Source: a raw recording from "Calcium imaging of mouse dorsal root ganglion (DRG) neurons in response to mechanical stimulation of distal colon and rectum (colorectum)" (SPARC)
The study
Colorectum, spinal nerves and attached T12 to S1 DRGs are kept alive ex vivo in warm Krebs solution. The colorectum is stimulated by distension, by fluid flow along its lining, and by chemicals, while DRG neurons are imaged, to characterise colorectal afferents and locate them in the ganglia.

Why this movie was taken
It is one of many recordings across animals, ganglia and stimuli, not chosen for what it shows. It is the L1 DRG of a male mouse, 18.7 weeks, zymosan group. VGLUT2 sensory neurons express GCaMP6f (brighter when calcium rises); widefield. The stimulus, read from the file name, is probably graded distension (steps from 15 to 60 mmHg); onset times are not recorded. Top: fluorescence, reduced in size. Bottom: same field, aligned, each spot's rise over its baseline relative to its surroundings (black none, white 4%), lightly smoothed in space and time; it hides field-wide changes, and focus shifts, movement or debris can light it up. One frame in 12 of 2100 was kept (175), so brief events can be missed. No time stamps; complete recordings of this series last about 30 to 35 s. Scale unknown.

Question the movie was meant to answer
Do any neurons in this ganglion change their calcium signal during the recording, and if so, where and when?

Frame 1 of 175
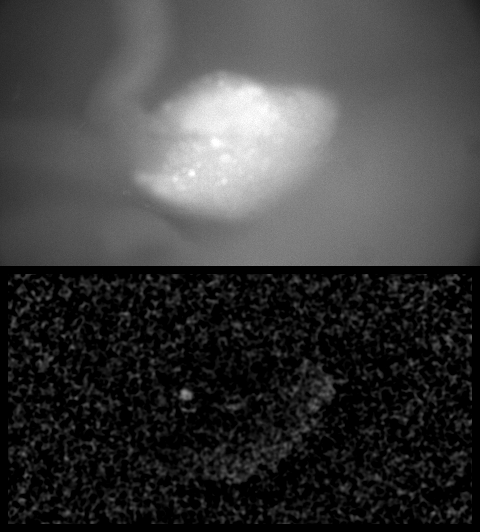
This is a living L1 dorsal root ganglion, a packed cluster of sensory cell bodies, with a pale strand beside it that is probably nerve or root. Each neuron sends one axon branch to the periphery and another to the spinal cord. In mice, the colorectal afferents in thoracolumbar ganglia travel mainly in the splanchnic nerves and make up only a small share of the cells. Stretching the gut wall opens mechanosensitive channels in their endings; spikes then travel to the ganglion, invade the soma and admit calcium through voltage-gated channels, which GCaMP6f reports. The distension probably applied here asks which cells respond and at what pressure; zymosan, an inflammatory agent, is used elsewhere to sensitise such afferents.

Most neurons show no distinct rise above their own baseline now. The few bright somata in the raw image therefore reflect high resting calcium, strong GCaMP expression or a shallow position, not a response. One compact, soma-sized spot, on the side of the ganglion near the strand, is already modestly raised, so one neuron may be active, or still recovering from earlier firing; whether the stimulus has begun is unknown. The faint crescent along the opposite margin follows the ganglion's edge, so slight movement or focus drift explains it better than neurons firing together.

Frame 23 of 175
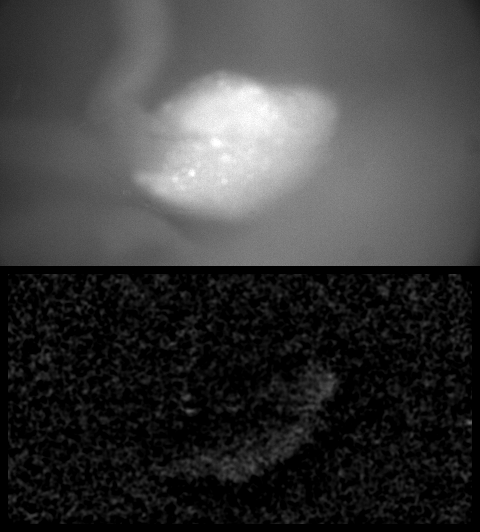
The single raised neuron on the strand side of the ganglion is returning toward its baseline: its soma-sized signal is clearest early in the interval, weakens, recovers slightly, and is down to about a quarter now. At this series' usual length, the interval covers about 4 s. In ex vivo DRG somata GCaMP6f usually returns to baseline within 1 to 2 s of a spike [PMC6513768], so the slow fall probably reflects firing that tapers off, or slow clearance of calcium by membrane pumps, endoplasmic reticulum and mitochondria. The small rebound could be a few more spikes, but it is too close to the flicker to count as a second response. The fall favours recovery from activity that began before the recording, though whether distension or spontaneous firing caused it is unknown.

The ganglion itself holds still throughout, and the marginal crescent keeps a constant strength, so movement does not explain the fall. No other neuron shows a clear soma-sized rise, so no new recruitment is evident. The thin arcs below this cell and nearby are parts of rings that also occur over tissue-free areas and at the same places in other recordings of this ganglion, so they are dust on the optics rather than cells.

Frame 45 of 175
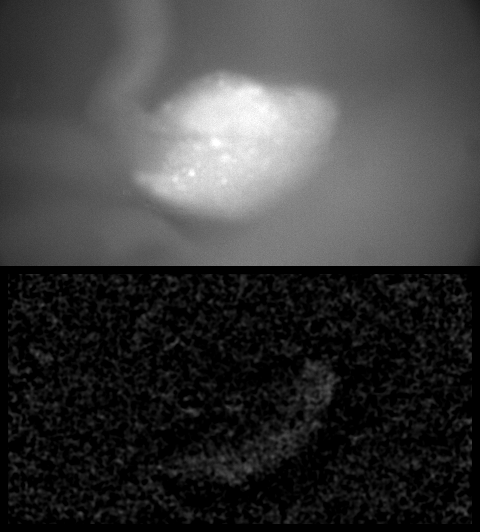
The ganglion stays quiet and still over this interval, which would be about 4 s at this series' usual length: no neuron shows a new, sustained soma-sized calcium rise. The neuron that was raised at the start has not fired up again. Its last trace fades in the first second or so, so the calcium from the earlier activity has been cleared to within the flicker about 5 s into the recording.

The arc just below this cell persists and briefly closes into a weak ring, but it is one of the dust rings, not a cytoplasmic rim around a dark nucleus. The marginal crescent stays steady as well, which fits a ganglion resting in one position. Nothing here suggests that the attached nerves are being pulled, so a distension step may not have begun; if one has, it has not visibly recruited colorectal afferents. Few L1 cells project to the colorectum, and deeper neurons may be missed by widefield imaging.

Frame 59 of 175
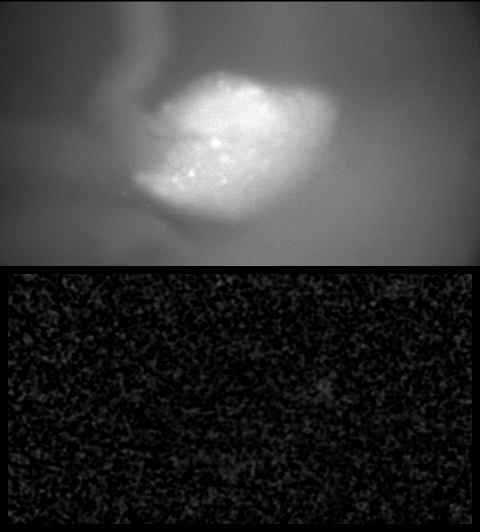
The ganglion shifts slightly away from the position it has held since the start and stays there, while its visible neurons remain quiet: no soma shows a new, sustained calcium rise over this interval, about 2.5 s at this series' usual length. The broad crescent along the margin starts to drop in the first frames and loses nearly half its strength within about a second, then fades further to a diffuse patch at the far corner, wider than one soma.

This fall confirms that the crescent follows the tissue's position, because independent neurons would not be expected to clear calcium together along the ganglion's edge. The first neuron's signal had faded while the ganglion was still, so calcium recovery remains the better reading there, and that cell has not become active again. The shift could come from bath flow, or from a pull through the attached nerves as the colorectum is filled. A first, weak distension step would fit, since other graded-distension recordings of this series also show the ganglion displaced in steps, but one small shift cannot establish it.

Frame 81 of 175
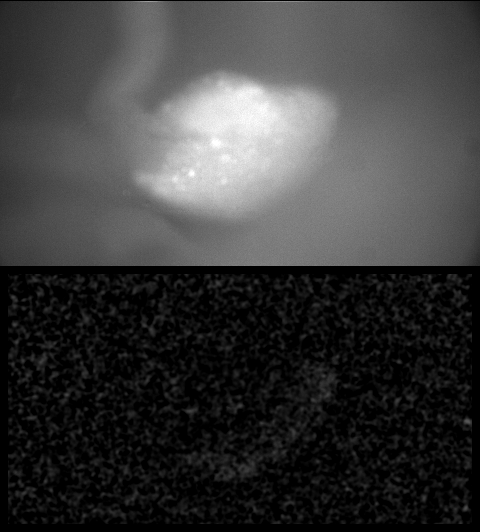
One small neuron at the ganglion's lower margin probably fires a brief burst. About three quarters of the way through this interval of roughly 4 s (at this series' usual length), a compact, filled spot appears in the marginal crescent, brightens by about 2% within one or two kept frames, and is gone about half a second after it started. The crescent around it holds steady meanwhile, so movement does not explain it. A few spikes that admit calcium and then stop would fit, although GCaMP6f in DRG somata usually takes 1 to 2 s to recover [PMC6513768], so a drifting particle cannot be excluded.

The ganglion had held its slightly shifted position for about 4 to 4.5 s and then returned to its starting one, which brings the crescent back halfway through; the crescent is weakening again now. The burst comes just under 1 s after that return. If the shift marked a weak distension step, the cell fired after the step, not during it, so spontaneous firing is at least as likely. The short arcs near the first neuron are dust rings, and that neuron has not reactivated.

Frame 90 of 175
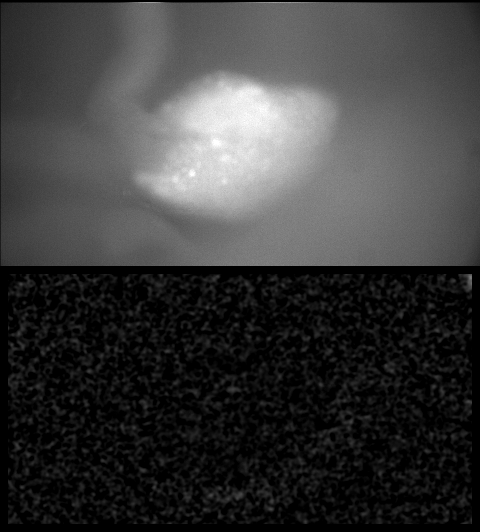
The ganglion shifts away from its starting position again, in the same direction as before and about twice as far, while its visible neurons remain quiet. The interval would last roughly 1.5 to 2 s at this series' usual length. The marginal crescent, which marks the starting position, weakens within the first few tenths of a second and goes on fading. A weak haze grows just beyond the ganglion's lower margin and off its far side; it lies outside the packed cell bodies, as expected where a displaced edge brings scattered light, and not where neurons could admit calcium.

A second pull through the attached nerves, stronger than the first, would fit a second distension step, but bath flow is not excluded.

Inside the ganglion, a tiny fleck in the densely bright region lies on a dust ring and is no stronger than the flicker. Neither the first neuron nor the marginal cell has reactivated. About halfway through the recording, the marginal cell's brief flash is the only new rise, so if these shifts are distension steps, the weaker ones have recruited no visible afferent with a sustained response.

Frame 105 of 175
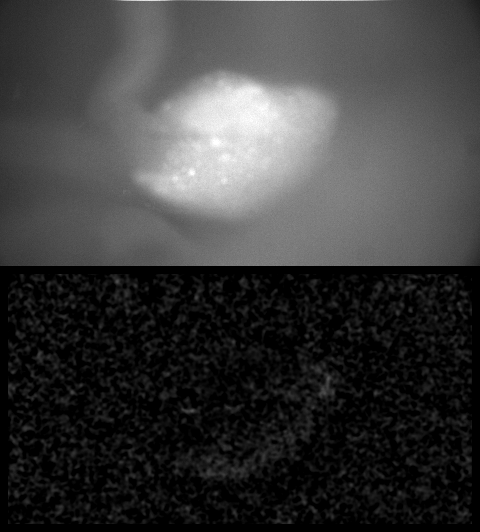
The ganglion holds its second displacement for most of this interval and then springs back to its starting position, while its visible neurons stay quiet, over about 2.5 to 3 s at this series' usual length. The rim beyond the lower and far margins strengthens and stays, then drops in the last frames as the broad crescent inside the margin returns within about 0.4 s. This second displacement has lasted a little over 4 s, almost exactly as long as the first.

Two displacements of equal length, the second larger, suggest stepped pressure in the colorectum pulling on the attached nerves better than irregular bath flow does. Other graded-distension recordings of this series show four such displacements in a row, and a published protocol from the same kind of preparation used four 5 s steps [PMC6513768]. The timing is still inferred, because pressure was not recorded.

The fleck in the densely bright region has become paired short arcs, which belong to dust rings that stay fixed while the tissue moves, so no cytoplasmic calcium rise is indicated. The first neuron has not reactivated, and no neuron rises during the step.

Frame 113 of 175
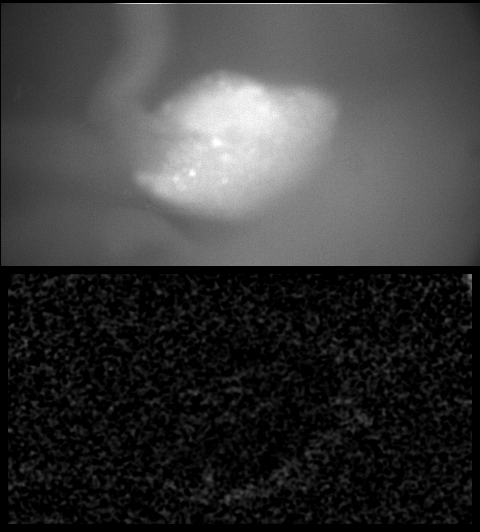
The ganglion rests at its starting position for a little over a second, then is displaced again, while its visible neurons stay quiet; the whole interval is about 1.5 s at this series' usual length. The broad marginal crescent holds steady at rest and then fades within about 0.4 s, and a thinner, weaker rim appears farther out, just beyond the ganglion's lower and far margins.

The picture's borders shift inward while the ganglion stays in place, because alignment has compensated for a real sideways movement of the tissue, in the same direction as before. This third displacement follows the second after a pause of about 1.5 s and already matches its size. That regularity again fits a new distension step pulling through the attached nerves, though pressure was not recorded.

The small arcs near the first neuron, one of which briefly curls into a partial ring, are dust made visible by the movement and say nothing about calcium. No afferent is visibly recruited in the first moments of this displacement.

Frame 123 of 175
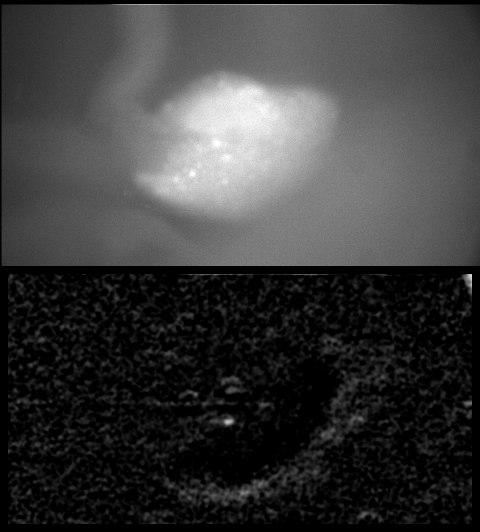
One neuron near the middle of the ganglion begins the first sustained calcium rise of this recording. A faint patch is visible there about 1 s into this interval of nearly 2 s (at this series' usual length), roughly 1.5 s after the third displacement began. It then strengthens into a compact, filled spot about one soma across, up about 3% in the raw fluorescence, matching a cell body that now stands out more clearly. It is not the neuron that was fading at the start, nor the one that flashed at the margin.

The ganglion had already shifted: the outer rim and the dust arcs strengthened first, and they changed little while this spot grew. The other somata are no crisper than before, so sharper focus is an unlikely cause. Spikes invading one soma and opening voltage-gated calcium channels fit best.

If the displacements mark distension steps, the cell was silent through the two weaker ones and starts firing during the third and largest so far, as a higher-threshold colorectal afferent might. Spontaneous firing would also fit; persistence followed by a smooth decay would strengthen the calcium reading.

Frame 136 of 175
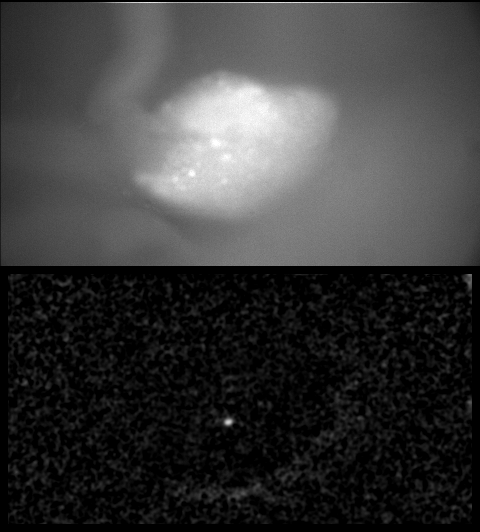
The mid-ganglion neuron keeps its calcium raised for the whole interval, about 2 to 2.5 s at this series' usual length. Its soma-sized signal strengthens a little further, to about 4 to 4.5% in the raw fluorescence, then holds a plateau with small fluctuations. It is only somewhat weaker now, although the ganglion has just moved back toward its starting position and the outer rim and dust arcs have almost vanished within about 0.4 s.

Movement should have removed this spot along with the arcs, and the spot stays on the same cell whether the tissue is displaced or not, so a real calcium rise in one neuron is the better reading. A plateau this long probably means repeated spikes keep reopening voltage-gated calcium channels faster than the cell clears the calcium, though slow clearance after a short burst could contribute.

The third displacement, now ending, has lasted a little over 4 s, like the two before it. If it was a distension step, this cell responded late in it and fired until about its end, as some colorectal afferents do during a held distension. Spontaneous firing remains possible. No second neuron joins it.

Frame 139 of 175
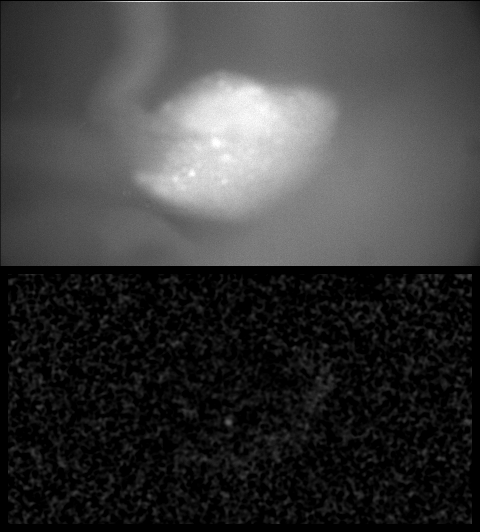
The mid-ganglion neuron is now clearing its calcium, probably because it has stopped firing or slowed sharply. Its soma-sized signal falls in every frame, to less than half of the plateau after about half a second, at this series' usual length. The cell also stands out less in the raw fluorescence.

A fall this quick fits GCaMP6f following calcium as pumps, endoplasmic reticulum and mitochondria remove it. It makes slow clearance after a short burst a weaker explanation for the preceding plateau, and repeated spiking a stronger one. The fall begins within a fraction of a second of the ganglion's return, so the end of a distension step would explain it well; adaptation, or the chance end of a spontaneous train, could also do so.

A weak, diffuse band returns inside the margin because the ganglion is nearing its resting position, where the same crescent appeared before. The tissue as a whole has not lost sharpness, so defocus is an unlikely cause of the fall. The neuron rose during a displacement and outlasted its reversal, so movement alone explains it poorly. No other neuron joins in.

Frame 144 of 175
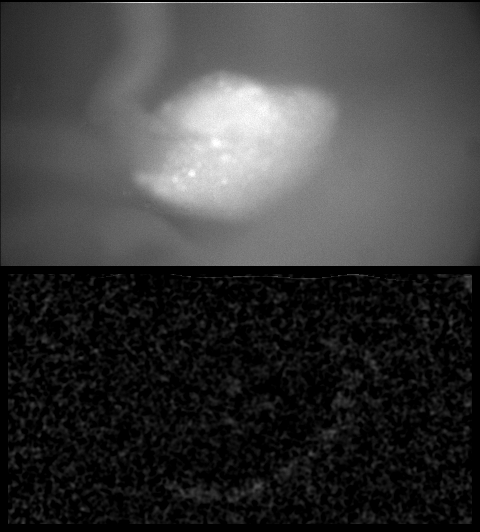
The mid-ganglion neuron all but finishes clearing its calcium: its remnant weakens and sinks close to the flicker within about half a second, at this series' usual length, with no clear rebound. Its whole fall from the plateau therefore takes a little over 1 s. That persistence followed by a smooth decay is what repeated spiking that stops would produce, as calcium pumps and stores restore the resting level and GCaMP6f releases its calcium; recovery in 1 to 2 s is usual for DRG somata [PMC6513768].

Over the same half second the band inside the margin strengthens while the neuron fades, because the ganglion is settling fully into its starting position. The two go in opposite directions, so a single displacement explains the cell's signal less well.

In the last steps the band collapses and is replaced by a thinner rim farther out as the picture's upper border shifts, so a fourth displacement is beginning, about 1.5 s after the third ended. No other neuron shows a soma-sized rise. The firing ended close to the end of the third displacement, which favours a link with distension, but one coincidence cannot prove it.

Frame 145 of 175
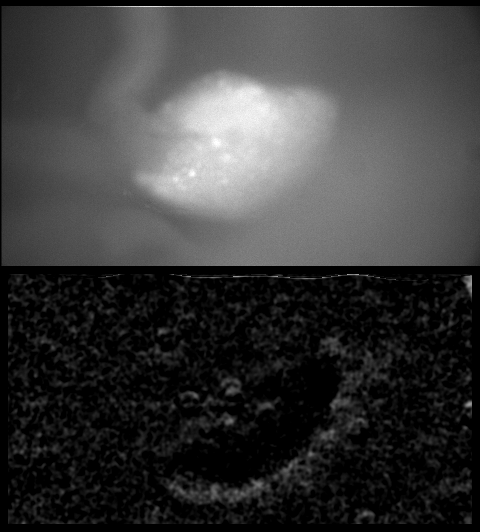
The ganglion is displaced abruptly, farther than at any earlier time, and the mid-ganglion neuron may be admitting calcium again. Within this single step, about 0.2 s at this series' usual length, the rim outside the lower and far margins strengthens while a dark band opens just inside it. Calcium entry would brighten individual somata; a bright and dark pair along the ganglion's edge is what a moved edge produces. The picture's upper border also jumps further inward, and some small somata soften, so both sideways movement and a focus change are likely. A fourth distension step, stronger than the others, would fit this place in the sequence.

Several short arcs appear together, one stacked above a second patch. They are dust rings exposed by the shift, not somata. A small, compact fleck has a different origin: it lies on the recently active neuron itself, whose raw fluorescence rises by about 2.5% in this step. Renewed firing is the likelier reading, but displacement alone can alter the light at this spot a little, so it is not secure unless it changes while the tissue holds still.

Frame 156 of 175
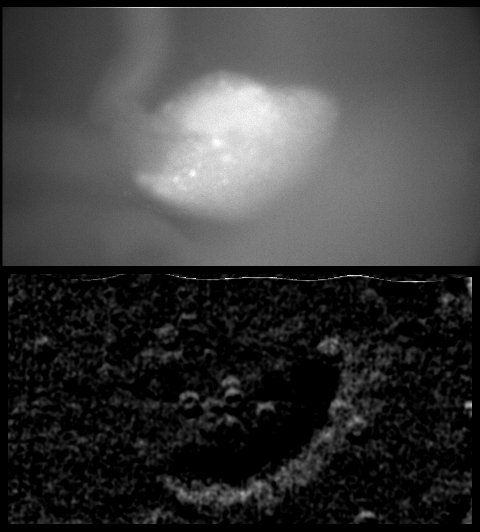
The mid-ganglion neuron that was active earlier very probably fires a second, shorter and somewhat weaker train while the tissue stays displaced. Its compact spot strengthens soon after the jump, to about 3.5% against more than 4% before, stays raised for about 1 s, then fades over somewhat less than 1 s to a thin arc. The interval lasts about 2 s at this series' usual length.

The spot sits on the same cell as the first response, and the marginal rim and dust arcs keep their strength as it fades, so a steady displacement does not explain the fall. Brief spiking followed by calcium clearance fits. The rise coincided with the jump, so part of its height may come from the displacement, and a slight focus change cannot be wholly excluded.

If this displacement is a stronger distension step, the neuron responded at once and then adapted while the step was held. Splanchnic mesenteric afferents in other studies often adapt rapidly and have thresholds in the noxious range [PMC6288476], which would fit, but neither this cell's ending nor the pressure is known. No other soma fills in.

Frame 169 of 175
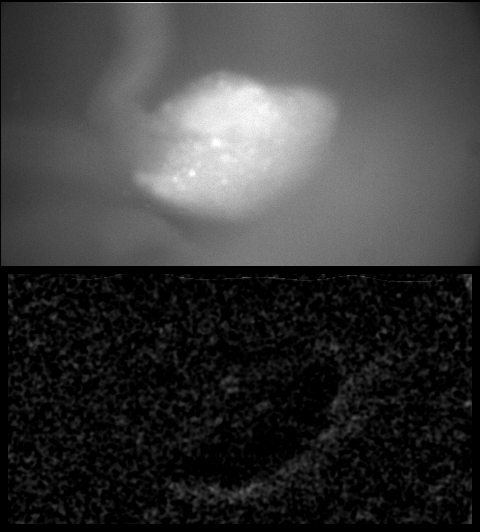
The ganglion stays in its displaced position for most of this interval, then abruptly returns toward its starting one, and no neuron shows a new calcium rise. The interval lasts about 2 to 2.5 s at this series' usual length. The marginal rim and the dust arcs barely change until near the end. They then fade together within about 0.4 s, as the picture's upper border slides back outward, so a passive spring-back is likely, perhaps from slackening tension in the attached nerves.

This fourth displacement has lasted a little over 4 s, like the other three, and was the largest of a growing series. Four equal, increasing shifts are what graded distension from 15 to 60 mmHg would impose on a ganglion tethered to the gut, so they probably give the missing stimulus times.

The mid-ganglion neuron does not fill in again, so its second train ended well before the step did. The thin arc left there persists and fades with the rim, so that remnant was displacement. A held displacement gave a steady signal, which favours brief firing for the earlier rise and fall.

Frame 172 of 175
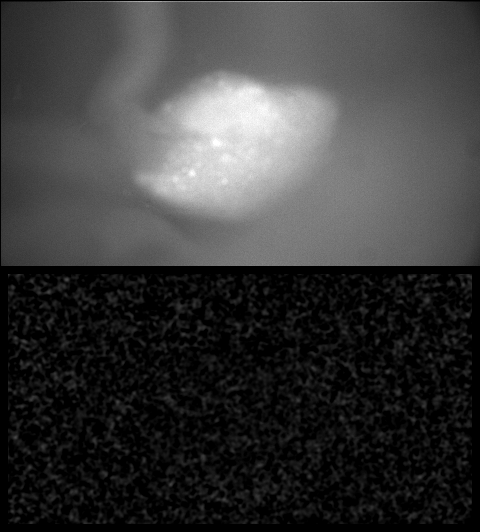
The ganglion all but completes its return to its starting position, and its visible neurons are at rest. Within about 0.4 s, at this series' usual length, the rim along the lower and far margins, the dark band just inside it and the last dust arcs fade together. Only flicker is left, and several small somata look crisper in the raw fluorescence. So nearly complete a reversal suits passive elastic recoil of the tissue, perhaps as pressure in the colorectum falls and tension in the attached nerves slackens.

With displacement almost gone, this is a cleaner view of the cells than most of the preceding seconds. The mid-ganglion neuron, the one that was fading at the start and the one that flashed at the margin all sit at baseline, so any calcium from earlier firing has been cleared to within the flicker. No other soma holds a residual rise, which argues against a lasting response to the displacements, though a brief or deep one could have been missed.

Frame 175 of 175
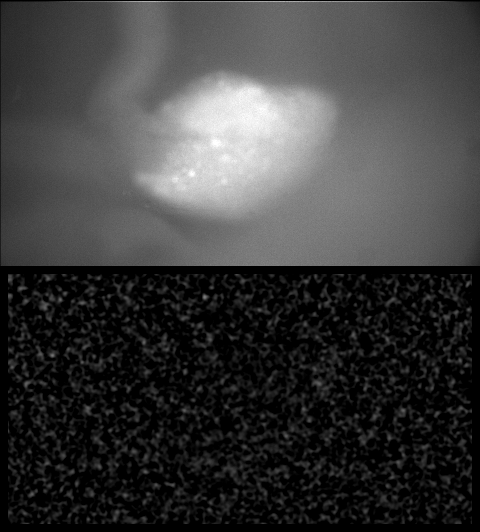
The ganglion ends the recording at rest: over this last half second or so, at this series' usual length, no neuron rises above its baseline. Flicker strengthens in the final frame, but equally over the tissue-free surroundings, so it is not calcium; temporal smoothing probably has fewer frames to average at the end. A very faint, diffuse patch toward the far margin is broader than a soma and suits slight residual drift.

Across the recording, the mid-ganglion neuron gives the clearest responses: a rise, a plateau of about 2 to 2.5 s and a decay of a little over 1 s, probably a train of spikes, followed by a second, shorter rise. Both fall within the last two and largest of four step-like displacements that probably mark distension, so this cell may be a distension-sensitive colorectal afferent, though pressure was not recorded. The neuron fading at the start was recovering from firing before any displacement, and the cell at the margin flashed once between the first two. Such sparse activity fits the few colorectal afferents expected in L1; deep or brief responses may have been missed.

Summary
DRG neurons carry signals from the gut wall. Spikes invade the soma and open voltage-gated calcium channels, which GCaMP6f reports. Times assume the usual 30 to 35 s length.

One neuron near the strand starts with raised calcium and fades over about 5 s while the ganglion is still, so it was recovering from earlier firing. The ganglion is then displaced and released four times, each for a little over 4 s and each farther than the last (about 8 to 13, 15 to 19, 21 to 25 and 27 to 31 s). These shifts probably mark the four distension steps, pulling on the attached nerves. Between the first two, a small cell at the lower margin flashes for about half a second.

During the third displacement, at about 22 to 24 s, one mid-ganglion neuron rises by about 4%. It holds a plateau of about 2 to 2.5 s, outlasts the release briefly, and decays in a little over 1 s, probably because repeated spiking stops and pumps and stores clear the calcium. It rises again as the fourth displacement begins, somewhat weaker, and fades while that displacement is held. The tissue is almost back in place at the end, with no lasting rise.

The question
Yes, in part. One neuron near the middle of the ganglion changes its calcium: it rises from about frame 120, stays raised to about frame 137 and is close to baseline by frame 143. Its survival when the displacement reversed near frame 136 is the best evidence against movement. A second rise, between frames 145 and 156, is very probable: it began with a displacement but faded while the displacement held. A neuron on the strand side is raised in frame 1 and fades by about frame 28, so its onset was missed. A small cell at the lower margin brightens by about 2% in frames 75 to 76, probably a brief burst, though a drifting particle cannot be excluded. No other cell shows a convincing rise. The small arcs and rings are dust on the optics: they stay at the same camera positions in other recordings and also lie outside the tissue. Brief, deep or ganglion-wide signals could be missed.

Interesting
1. The mid-ganglion neuron is silent in the two smaller displacements and active in the two larger ones. If these are distension steps, it behaves like a higher-threshold afferent. Against a fixed threshold, in another distension recording of this ganglion a cell at the same place fired around the smallest step and not in the largest. Confidence in the link is low to moderate. Record pressure, repeat the series, and move the ganglion without distension.

2. The cell's two responses differ in time course: it starts about 1.5 s into the third displacement and fires to about its end, but responds at once to the fourth and fades within about 2 s. A stronger stimulus may recruit it faster and let it adapt, or the bursts may be spontaneous. Confidence is low, with two events. Record spikes during imaging over repeated steps.

3. The ganglion's own movement is a usable stimulus marker. Four shifts of equal length and growing size also occur in three other distension recordings of the series, and a published protocol from this kind of preparation used four 5 s steps [PMC6513768]; two shear recordings did not show them. Confidence is fairly high for the timing and low for the pressure at each step. Film the gut or log pressure alongside the ganglion.

